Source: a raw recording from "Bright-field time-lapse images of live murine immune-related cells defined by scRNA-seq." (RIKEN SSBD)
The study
The depositors filmed single live mouse cells, then isolated each with an automated cell picker and assigned its type by single-cell RNA sequencing. One set covers three cell lines (T cell, leukemia, hematopoietic progenitor); the other covers primary blood CD4+ T, CD8+ T and B cells.

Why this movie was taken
It is one of many recordings in a collection linking bright-field movies to sequencing-defined cell types, and was not chosen for a particular event. It shows one cell typed as leukemia line, from the three-line set, apparently imaged as a mixture (inferred from the file name). No treatment or stimulus is recorded; medium, temperature and substrate are unknown. Imaging is label-free transmitted light (Nikon Ti2-E, 20x), one focal plane; grey levels are optical contrast and depend on focus. There are 30 frames, 1 min apart, 0 to 29 min. The field is 32 x 32 µm, enlarged 4x to 0.08 µm per pixel, so fine detail is interpolated. Contrast is fixed; no frames were dropped or averaged. The crop appears re-centred on the cell in each frame (inferred), so travel cannot be measured.

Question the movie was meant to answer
What do the outline, size and internal bright-field texture of this cell look like over 29 min, and do they change?

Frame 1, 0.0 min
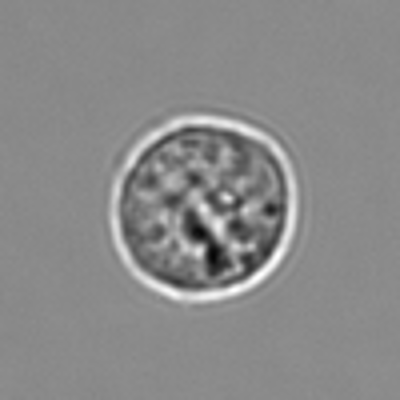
This is a single mouse leukemia-line cell, a transformed blood cell. Such cells typically carry a large nucleus inside a thin shell of cytoplasm packed with mitochondria, vesicles and sometimes lipid droplets. A contractile actomyosin cortex beneath the membrane works against internal pressure to keep a weakly attached cell round, while ion pumps and channels hold its volume steady. No stimulus is recorded, so the recording probes resting behaviour: whether the cortex stays uniform or pushes out blebs or protrusions, whether volume drifts, and how organelles rearrange over half an hour.

At the start the cell is rounded and apparently intact, about 14 µm across, with an unbroken edge and no blebs, uropod or lamellipodium. It is not a perfect circle: one short flat meets a gentle corner. Its roundness is informative, because three other cells recorded from this line are often drawn out, with tails or thin veils. This one is in an unpolarized state. Its interior is coarsely granular. The strongest refractive contrast is an elongated dark body beside a bright streak, running from near the centre toward one edge, with a compact bright granule nearby. These could be clustered organelles, vacuoles or a fold in the nucleus; without labels, and with contrast that flips with focus, I can't tell which. No nuclear boundary is clear. Mitotic rounding is possible, since the dark body might be condensed chromatin, but unpolarized interphase leukemia cells are also round (in cultured chronic lymphocytic leukemia only 10 to 38% polarize spontaneously [PMC7010256]), so one frame cannot settle it.

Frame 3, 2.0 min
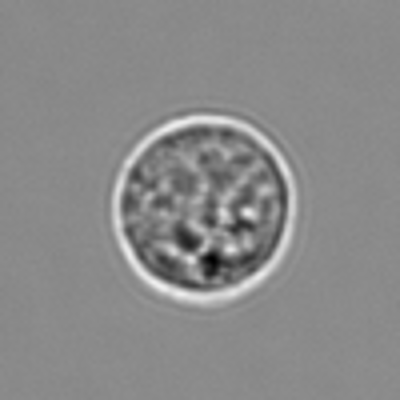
The cell's organelles are shifting within minutes while its surface settles: the short flat and corner seen at the start relax, the outline becomes nearly circular, the diameter is essentially unchanged at about 14 µm, and no bleb or protrusion appears. Much of the fine granular texture differs from minute to minute, as expected when motors and active cytoskeletal fluctuations jostle mitochondria and vesicles. Small rolling or vertical movement of a weakly attached cell would also bring different organelles into focus.

The elongated dark body now reads as two compact bodies, each roughly 1.5 to 2 µm across. They looked joined at the start, were distinct by 1 min and remain so, lying slightly nearer the cell edge, while the bright streak beside them has broken up. Their centres, about 2.6 to 2.8 µm apart, have not moved apart, so this is not chromosome segregation. Two separate organelles or vacuoles now fit better than one nuclear fold or a metaphase plate, although a focus change could have revealed the gap. Their persistence suggests they are larger or more tightly held than the surrounding granules.

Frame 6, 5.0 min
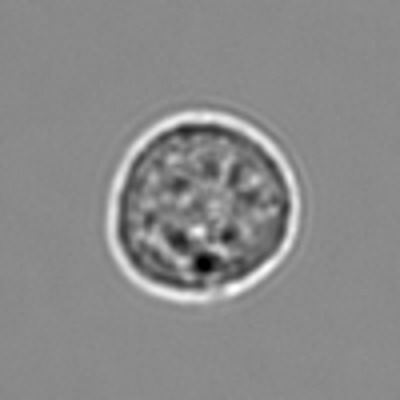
The cell is no longer evenly round. By 3 min one side has flattened, and by 5 min the outline is gently angular, with a straighter stretch beside the cell's darkest body and a small break in the bright rim there. The flattened sectors differ from minute to minute, which suggests local, changing differences in actomyosin tension or membrane attachment, though weak contact with the substrate could also reshape the cell. No bleb or sustained protrusion forms. The cell looks about 0.4 µm wider than at 2 min, but one focal plane cannot separate slight flattening from swelling.

The two dark bodies stay on the same side, about 2.8 to 3.3 µm apart. The finer granules on the rest of the cell turn with them, by roughly 10° about the centre, while also changing among themselves. That shared turn suggests the cell has swivelled slightly in the plane of view, with organelle motion and focus changes added on top. The steady spacing still gives no sign of chromosome segregation.

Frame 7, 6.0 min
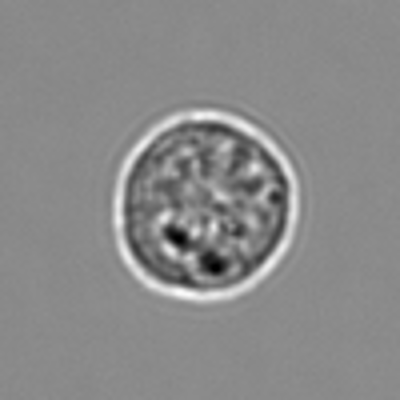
The cell has regained a more even shape: the gap in the bright rim beside the darkest body has closed and the cell is about 0.5 µm narrower along one axis, its other axis nearly unchanged. The apparent widening by 5 min was therefore at least partly a reversible shape change rather than steady swelling. Gentle flattening now shows along other sectors, consistent with cortical tension or membrane attachment varying from place to place. No bleb forms. The cell's contents have also swung back by roughly 6 to 9°, undoing most of the small turn of the previous minutes, so the swivel is reversible.

Inside, the inner dark body has become much darker, with bright flanks, and the outer one looks broader. Both could have moved vertically through the focal plane, since a dense or refractile organelle changes contrast this way; real growth within a minute is less likely. Their centres are now roughly 3.5 µm apart, up from about 2.8 µm, because the outer body followed the backward swing and the inner one did not. This one-minute shift fits loosely coupled organelles, and two compact bodies on the same side still do not resemble separating chromosome plates. A small dark granule near the cortex, seen at 4 min and lost at 5 min, is visible again.

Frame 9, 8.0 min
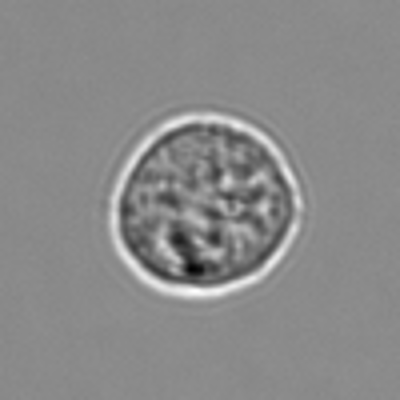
The whole cell appears to swivel in the plane of view. Between 6 and 8 min the dark bodies move about 20° around the cell's centre, and the finer granules elsewhere turn the same way by about 12°. The outline turns too: its longest and shortest diameters stay near 14.7 and 13.9 µm while the long axis shifts round by about 25°. A cell resting loosely on the dish could turn like this passively; transport along the cytoskeleton would not carry the outline as well. Some local reshaping is superimposed, because by 8 min a blunt corner, where the bright rim is thinner, stands beside a straighter stretch of edge. Local cortical relaxation could produce it, but so could a slight tilt or substrate contact. It is too shallow to call a bleb or protrusion.

The two dark bodies have come back to about 2.7 to 2.9 µm apart, mostly because the outer one shifted toward the inner by 7 min. This shows that the wider spacing at 6 min was a brief excursion and further weakens chromosome segregation as an explanation. By 8 min the inner body has faded and a dark bridge links the pair, recalling their joined look at the start. They are probably neighbouring organelles moving through focus; fusion can't be inferred.

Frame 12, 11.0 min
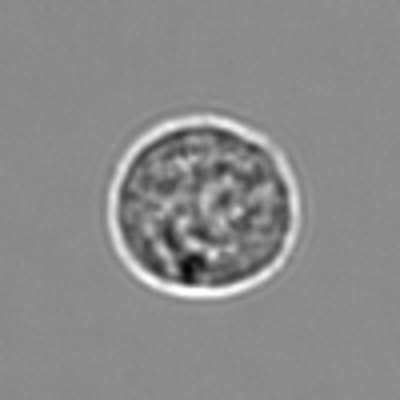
The cell keeps most of its shape: it is still slightly oval at 11 min, about 14.7 by 13.8 µm, and the flat beside the organelle cluster persists from 8 to 11 min. The blunt corner seen at 8 min softens at 9 min, sharpens again at 10 min and is gone from that place by 11 min, while another sector peaks briefly at 9 min. Corners that come and go within a minute or two fit a contractile actomyosin cortex that keeps remodelling, though small tilts could add to them. The longer-lived flat suggests something steadier, perhaps a stiffer patch of cortex, the bodies packed beneath it, or substrate contact. Overall size is about unchanged, so there is no sign of volume loss or sustained swelling.

The paired dark bodies stay on the same side, about 2.7 to 3.0 µm apart and at nearly the same angle, and the dark bridge between them has gone by 9 min, which argues against fusion. The outer body becomes arched at 10 min and hooked at 11 min, while the inner one narrows to a curved, fainter streak. Such curved edges suggest rounded vacuoles or droplets, or folded membranes, turning or crossing the focal plane, rather than compact chromosomes.

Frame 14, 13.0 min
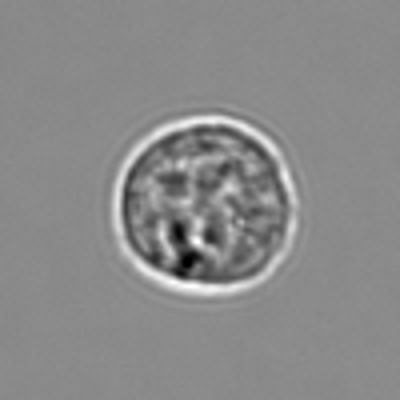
The large organelles on the cell's dark side now look more like a cluster than a simple pair. By 12 min the outer body's hook has resolved into two dark lobes, one against the cortex and one further in, and by 13 min these merge again into one irregular body. The inner body darkens, and a third dark patch, faint at 11 min, sharpens about 2.5 µm to its side across a bright spot. Several vacuoles, droplets or membrane folds packed together and tilting through focus would explain this; fusion or new formation need not be involved. From 11 to 12 min the cluster and the granules elsewhere turn together by about 9°, so the cell has swivelled a little further. The irregular group still gives no sign of chromosome segregation.

The side beside this cluster stays flattened and is at its flattest so far by 13 min, while a sector well around the edge has a thinner, slightly dented rim. The cell's diameters are about 0.2 to 0.35 µm smaller than at 11 min, within earlier fluctuations and sensitive to focus, so volume loss is not established. A small dark granule near the cortex appears only at 12 min, so it probably moved through the focal plane.

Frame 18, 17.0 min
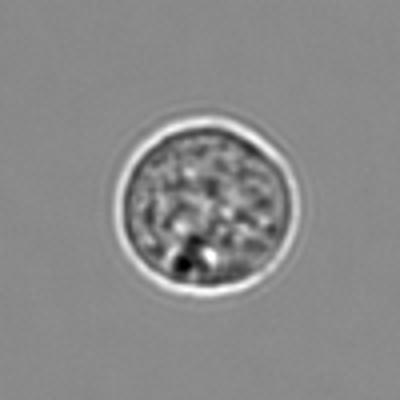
The cell's flattened sectors move while it holds its size, about 14 by 13.5 µm, which suggests a local change in cortical tension. The side beside the organelle cluster, flattened at 14 min with a patchy rim, rounds out by 17 min. A straight stretch forms on the opposite side from 15 min and is still there at 17 min, meeting its neighbour at a corner that is sharpest at 16 min, with a thinned rim, then softens. The corner's rise and fall over about three minutes fits local cortical remodelling, though tilting could contribute; the flat outlasts it. No bleb forms.

The cluster packs more tightly: its inner and outer bodies go from about 2.5 to 2.0 µm apart, joined by a dark bridge, while the third patch fades by 16 min. The outer body splits into two lobes at 15 min and draws together again, so it is probably several neighbouring organelles turning through focus. Converging bodies are the opposite of chromosome segregation. A separate granule near the far cortex, darkest at 15 min, stays nearby as it dims. The cluster rocks by a few degrees but makes no net turn around the cell.

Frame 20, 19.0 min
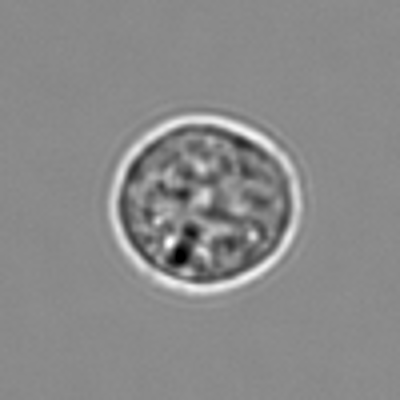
The cell becomes more oval than at any earlier time, without collapsing or blebbing. At 18 min several straighter stretches meet at blunt corners, and the rim beside the organelle cluster is broad and smeared. By 19 min these blend into a smoother outline about 14.7 by 13.4 µm, with the long flattened stretch still on the side away from the cluster. The overall area has hardly changed, so one axis lengthens while the other shortens and this is not swelling. A lasting difference in cortical tension, weak substrate contact or tilt could each cause it; no front or tail forms, so directed polarization is not established.

The two main dark bodies stay about 2.2 µm apart and shift slightly inward together, so the tighter packing noted at 17 min has held. The bridge between them clears at 18 min and they nearly touch again at 19 min, while the strongest bright flank switches sides. Adjoining organelles tilting through focus explain this better than fusion. Finer granules rearrange more freely, and a dark streak near the centre is new at 19 min but unidentified.

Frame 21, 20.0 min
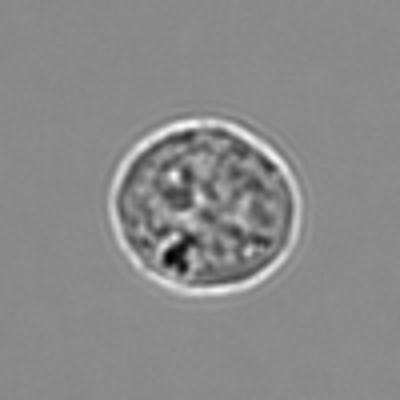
The cell's large organelles have packed into their tightest arrangement so far. The two main dark bodies, just touching at 19 min, now form one irregular mass, as the inner body's centre has moved about 0.9 µm toward the outer one, leaving them roughly 1.6 µm apart. A small extra lobe points toward the cortex, and the bright spot beside the mass has become a curved band. Lobes here have merged and split before, so overlap of neighbouring vacuoles, droplets or membrane folds as they tilt is likelier than fusion. Elsewhere the central dark streak has broken into patches, and a bright granule beside a rounded grey patch has come into view across the cell, so the streak was probably a passing alignment of granules.

The cell stays intact at about the same area and slightly more oval, near 14.8 by 13.5 µm, with no bleb. The flat away from the cluster has now lasted about five minutes, with blunter corners at its ends. A feature that durable points to a lasting difference in cortical tension or stiffness, or to substrate contact, more than to a passing fluctuation; tilt remains possible.

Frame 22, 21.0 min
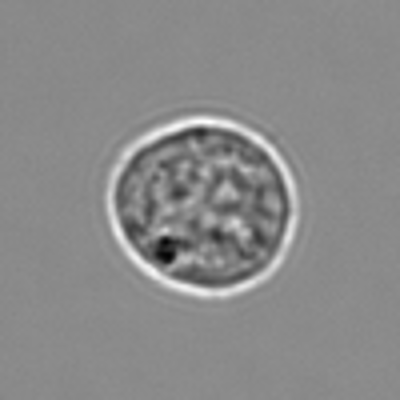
The cell swivels further: the organelle cluster moves about 11° around the centre in one minute, and the granules across the rest of the cell turn the same way by about 16°, among the largest turns so far. Because contents well away from the cluster share the motion, rotation of the cell explains it better than transport of the cluster alone. The cluster also becomes more compact. The irregular mass of 20 min is now two rounded, touching dark lobes with centres only about 1 µm apart, slightly closer to the cortex. The small lobe that pointed toward the cortex is no longer distinct, the inward arm has faded to a thin grey extension, and the curved bright band has shrunk to a spot. The group has probably also tilted through focus, so these lobes cannot be matched confidently to the original inner and outer bodies, and fusion is still not shown. Across the cell, the bright granule and its rounded grey patch have lost their form, so that pairing was transient too.

The cell's flatter sectors change as it turns: the long-lived straight stretch away from the cluster has rounded out, while the edge beside the cluster and another sector have straightened. The cell stays oval at nearly the same size and no bleb forms, fitting rotation plus local tension changes or slight tilt.

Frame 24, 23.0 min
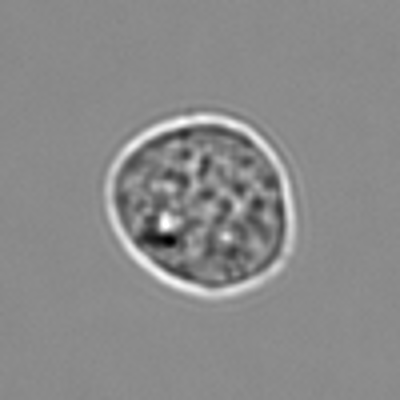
The cell reaches its most elongated shape, about 15.3 by 13.3 µm at 23 min, while its area is unchanged. Two blunt corners, one with a thinner rim, stand at nearly opposite ends of the long axis; the edge flattens across from the organelle cluster and stays straight beside it. Having built up since 18 min, this is a sustained change of shape rather than a one-minute flicker. Uneven cortical tension or weak substrate contact could hold the cell oval, and an abortive polarization is possible, but no front, tail or bleb forms, and tilt could contribute. The cluster moves a further 11° around the centre and the rest of the contents turn the same way, so the cell is still swivelling.

The large organelles stay grouped but rearrange again, so the compact two-lobed form at 21 min was brief. By 22 min the cluster opens into an irregular, several-lobed dark patch with a strong bright spot on its inward side. By 23 min the dark lobes line up as a bar about 3 µm long reaching toward the cortex, and the bright spot is larger. Neighbouring refractile vacuoles, droplets or membrane folds turning together through focus would explain this. A bar alone might suggest a metaphase plate, but its off-centre position and rapid changes of form argue against that. Elsewhere, a grey patch ringed by brightness appears only at 22 min, and scattered dark granules sharpen at 23 min, perhaps mitochondria or vesicles entering focus.

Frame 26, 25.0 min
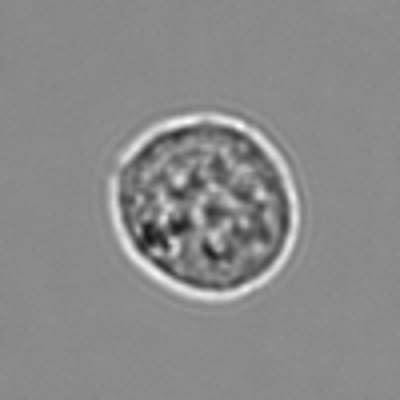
The cell's organelle cluster opens again into separate bodies, so the bar at 23 min was another passing alignment, which further weakens the metaphase-plate reading. At 24 min the bar turns lobed and a dark arm curves around the shrinking bright spot. By 25 min an elongated body near the cortex and a smaller one further in lie about 2.3 µm apart, while the strongest bright flank has moved to the side facing the cortex. Neighbouring vacuoles, droplets or membrane folds tilting through focus probably explain this. About 3 µm from the inner body, a dark granule at 24 min becomes a hook around a bright patch at 25 min. It might be the third patch seen earlier, but its identity cannot be traced.

The cortex rounds out the flattened side across from the cluster by 25 min, while a straight stretch forms elsewhere, ending in a small step and gap in the rim. Local tension or membrane-attachment differences, or tilt, could cause this. Size is unchanged and no bleb forms.

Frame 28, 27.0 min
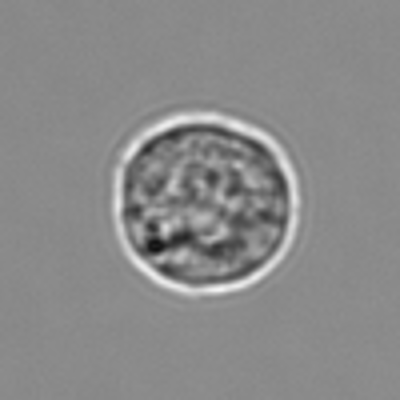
The cell rounds up and swings back. Its long axis shortens from about 15.0 to 14.6 µm while its short axis widens slightly at nearly the same area, so the oval shape relaxes without volume loss being needed. The cluster and the granules elsewhere turn together by roughly 13 to 15° in the direction opposite to their earlier drift, so the rotation can reverse, as expected of a loosely held cell more than of steady directed transport. The local step seen at 25 min smooths out: the rim is continuous there by 26 min, though still thin, leaving a shallow flattened, slightly dented stretch. The rim thins briefly across from it at 26 min and recovers within a minute, while another edge straightens. These short-lived changes fit local tension differences or slight tilt, and no bleb forms.

The organelle cluster draws together into three rounded lobes at 26 min. By 27 min it shows a compact, very dark body near the cortex, a smaller fading one beside it and an arm reaching inward. The discrete round profiles favour vacuoles or droplets over membrane folds. The neighbouring hook loosens into a broad patch that nearly meets the arm, probably by overlap. Finer granules look softer at 27 min, so a small focus shift may contribute.

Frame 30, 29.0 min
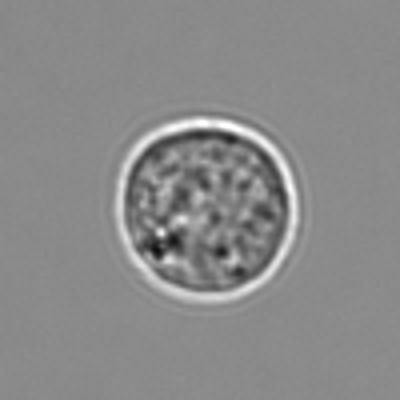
The cell ends the recording at one of its roundest outlines, still about 14 µm across and with no bleb. Faint corners at 28 min smooth out by 29 min, leaving only shallow flattening. The cluster now holds its place around the cell to within a few degrees. Over 29 min it has moved about 60° around the centre, and the rest of the contents have turned the same way by roughly 50°, with reversals. The reversible facets, passing oval phase and steady size fit an intact, loosely held cell with local tension changes and maintained volume, though tilt could contribute.

The large organelles stay grouped: the arm and dark body become a short lobed bar at 28 min, then an irregular patch around a bright spot. The neighbouring broad patch condenses into a compact granule, its nearest cluster lobe now about 3.8 µm away centre to centre, and the reopened gap supports overlap rather than fusion at 27 min. A second granule nearer the cortex appears at 29 min, probably by entering focus. The irregular lobes weaken my preference for vacuoles or droplets over membrane folds. No division occurs; the cell-cycle stage remains unknown.

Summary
This leukemia-line cell keeps itself rounded and intact for 29 min while its surface and contents keep moving. In such cells a contractile actomyosin cortex works against internal pressure, and ion transport sets volume; neither was measured here. The outline is nearly circular at 1 to 2 min, gently angular by 5 min, cornered at 8 and 16 min, then oval from 18 to 25 min, most so at 23 min (about 15.3 by 13.3 µm), and round again at 29 min. Sharp corners usually soften within one to three minutes, but broad flats last about five: beside the organelle cluster at 9 to 13 min, away from it at 15 to 20 min, and beside it again at 21 to 25 min. Local cortical tension could explain both, although tilt or substrate contact could contribute.

Inside, the cluster, the finer granules and, less certainly, the outline swivel together about the cell's centre, reaching about 70° by 25 min before turning back slightly. Beyond that shared turn, fine granules lose their pattern within minutes, whereas a few high-contrast bodies remain together. They look joined at 0 min, separate by 1 min, pack tightly from 17 to 21 min, line up as a bar at 23 min, open again at 25 min and end as an irregular patch. They are probably neighbouring vacuoles, droplets or membrane folds moving through focus. No bleb, sustained protrusion or division occurs.

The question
The movie answers this partly. The outline is clear: the cell stays nearly round with flats, corners and one passing oval phase, shown by the 0, 8, 23 and 29 min frames. Its mean diameter stays between about 13.9 and 14.6 µm with no lasting trend, so the projected size is essentially steady; volume cannot be measured from one plane. The interior remains coarsely granular with one off-centre, high-contrast cluster, whose form changes throughout (0, 17, 23 and 29 min). Organelle identity, the nuclear boundary and cell-cycle stage stay unresolved, and focus changes cannot be fully separated from organelle motion. A single cell cannot define the line's typical appearance: three other cells recorded from it carry tails or thin veils.

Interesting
1. The cluster moves about 60° around the cell between 0 and 29 min, and the granules away from it turn the same way minute by minute, reversals included. I am fairly confident that the cell's contents rotate together and moderately confident that the surface goes with them, so transport of the cluster alone is unlikely. The turning is no faster than thermal rotation of a free sphere this size in water (roughly 15° per minute), so it needs no active drive. Yet the cluster never tumbles out of view, so the cell probably rests on the dish and swivels mainly about a vertical axis. Three-dimensional imaging with surface landmarks, on adhesive and non-adhesive substrates, would test this.

2. The large bodies stay together while finer granules reshuffle, even after the shared rotation is allowed for, so they may be tethered or crowded beside the nucleus. Confidence is moderate, because identities are lost between frames. Lysosome, lipid-droplet, DNA and membrane dyes, imaged as fast z-stacks, would identify them and test for fusion.

3. The cell becomes oval for about eight minutes and carries long-lived flats, yet never polarizes as others of its line do. This could reflect local myosin activity, membrane attachment, a failed polarization or a rounded cell-cycle stage; I am fairly sure the shape changes are real, less sure of the mechanism. Myosin and F-actin reporters, myosin inhibition and a DNA dye would test it.

